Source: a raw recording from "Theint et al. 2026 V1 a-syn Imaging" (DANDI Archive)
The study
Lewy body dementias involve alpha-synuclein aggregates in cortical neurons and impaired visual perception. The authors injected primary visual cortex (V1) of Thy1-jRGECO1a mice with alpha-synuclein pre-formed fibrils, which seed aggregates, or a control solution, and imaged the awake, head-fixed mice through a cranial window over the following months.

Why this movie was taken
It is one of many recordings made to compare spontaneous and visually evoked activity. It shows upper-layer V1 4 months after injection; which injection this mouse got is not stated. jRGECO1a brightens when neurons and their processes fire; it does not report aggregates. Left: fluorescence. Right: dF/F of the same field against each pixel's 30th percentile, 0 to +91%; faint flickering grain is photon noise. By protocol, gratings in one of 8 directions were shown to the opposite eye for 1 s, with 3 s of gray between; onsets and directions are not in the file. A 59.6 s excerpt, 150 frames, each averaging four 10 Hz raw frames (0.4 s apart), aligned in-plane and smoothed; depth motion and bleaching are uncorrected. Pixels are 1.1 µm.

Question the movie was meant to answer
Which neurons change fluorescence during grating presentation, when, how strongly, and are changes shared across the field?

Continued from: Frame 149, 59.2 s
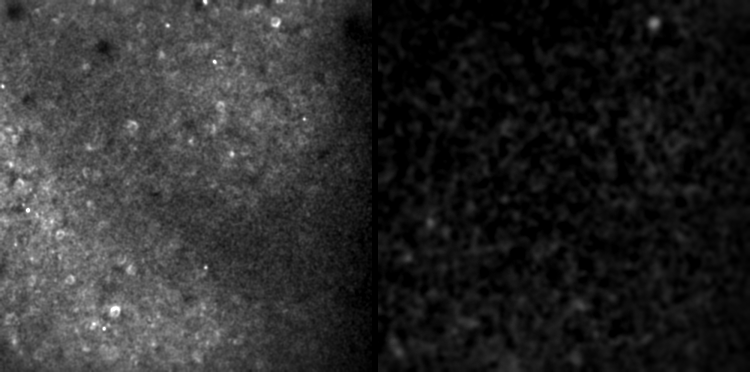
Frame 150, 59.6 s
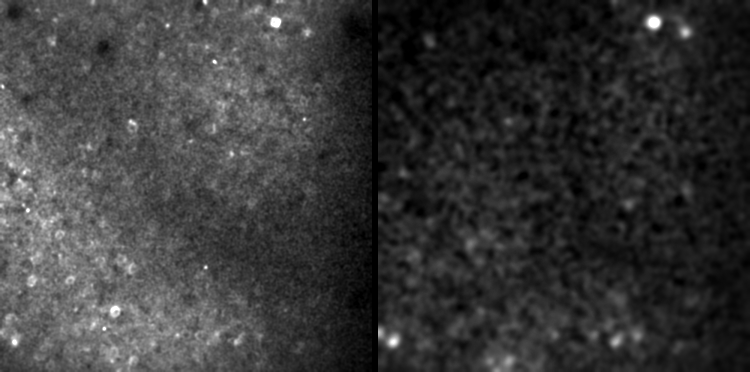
The V1 network restarts within 0.4 s, as shared input returns on the 4 s beat and a few neurons fire strongly. The upper-right neuron, already rising at 59.2 s, reaches the display ceiling; its ring was plainly visible beforehand, favouring calcium entry from its own burst. Its neighbour, the lower-left corner soma and a pair of lower-field sources join, while neuropil calcium more than doubles to about +11%, most in the lower left.

This rise comes 4 s after the one at 55.6 s. The same five sources were active together at 43.6 s and, more weakly, at 47.6 s, and the upper-right pair and corner soma also led the rise at 27.6 s. Those intervals are all multiples of 4 s, so the group is probably locked to the grating cycle rather than a chance spontaneous ensemble. Its return in consecutive cycles suggests that it is broadly tuned or responds to the change of stimulus, unless the same direction was repeated.

Tissue movement evoked by the stimulus could mimic part of this: the lower-field pair was barely visible at 59.2 s, and a lower-left ring appears without dF/F. The 58.0 s activation, only 1.6 s earlier, is off this beat and needs a different cause or a different phase of the stimulus. Without stimulus onsets or running records, vision and stimulus-evoked arousal remain unseparated.

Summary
Excitatory neurons in upper-layer V1 fire brief bursts. Calcium enters, jRGECO1a brightens, and clearance dims it again within a few tenths of a second (PMC6181368). Neuropil sums the activity of many dendrites and axons.

Over the minute, neuropil swung between shared rises and lulls, and one component kept a 4 s beat. Rises fell within 0.4 s of 3.6, 11.6, 15.6, 19.6, 23.6, 27.6, 31.6, 35.6, 39.6, 43.6, 47.6, 51.6, 55.6 and 59.6 s; the one due at 7.6 s was barely visible. On average neuropil was about 9% above baseline at that point of the cycle and about 4% below it 1.2 s later. Other rises fell off the beat (6.4, 21.6, 30.0 and 58.0 s). The deepest lulls were at 20.8, 32.8, 44.8 and 57.2 s. The strongest shared activation was at 43.6 s (nearly +20%).

Somatic firing stayed sparse, up to about sixteen cells at once, and kept changing members. Some neurons joined the shared rises, while others burst over quiet neuropil, as at 18.4, 49.2 and 52.8 s. The strongest bursts reached the display ceiling (1.6, 21.6, 25.6, 27.6, 30.0, 30.8, 39.2-43.6, 49.2-50.0, 52.4, 58.0 and 59.6 s), so their true peaks are unknown.

Shared input therefore probably biases the network, while each neuron's own inputs decide when it fires. Tissue motion is clear at 39.2-40.4 s, when inert puncta dim or smear, and probably exaggerates part of the turnover.

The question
Largely yes for timing, no for tuning. Neuropil and many neurons followed the 4 s grating cycle: about 44% of 98 active sources varied with it more than shuffled cycles would, against about 3% of 111 in this mouse's black-screen recording from the same month. The three other grating recordings examined also carried a 4 s neuropil rhythm, and the two black-screen recordings did not. The changes are therefore mostly stimulus-locked. Two patterns appear: some cells peak with the shared rise, while others are low then and active mid-cycle.

Individual bursts rose from near baseline to +91% dF/F or more, against shared neuropil changes of 5-20%. Neuropil changes were shared across the whole field, somatic changes only in part; in other V1 recordings neuropil responses to gratings are also widespread and more reliable than single cells (PMC5519560).

Because onsets and directions are not in the file, onset cannot be told from offset, and no tuning can be assigned. A stimulus can also evoke small body movements that drive V1, as sounds do (PMC9905016), so locking alone does not prove a visual response. Stimulus, running and pupil records are needed. The movie says nothing about the effect of alpha-synuclein.

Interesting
1. An upper-right pair, a lower-left corner soma and a lower-field pair are active together at 43.6, 47.6 and 59.6 s, and the first three also at 27.6 s, always at the same point of the 4 s cycle. They probably form a stimulus-locked group that is broadly tuned or responds to stimulus change. I am fairly confident of the locking, less of its cause: a small tissue shift in step with the stimulus is not excluded, although resting outlines look nearly the same at both phases. Test against stimulus logs and volumetric imaging.

2. Some neurons burst during neuropil lulls. This could mean strong private drive or raised excitability. I am fairly sure of the decoupling, but not of its cause. Test with neuropil-corrected traces, behavioural records, and control versus fibril-injected mice.

3. Several tiny, intense puncta persist from 0.0 to 59.6 s with little dF/F. They could be sensor trapped in lysosomes, as reported for Thy1-jRGECO1a mice (PMC6181368), or autofluorescent lipofuscin; they are not evidence of alpha-synuclein. Unsaturated ones kept nearly the same contrast in lulls and rises, so laser power did not cause the swings. I am confident they persist, but unsure what they are. Test with spectral imaging, LAMP1 and phospho-synuclein staining, and sensor-negative mice.

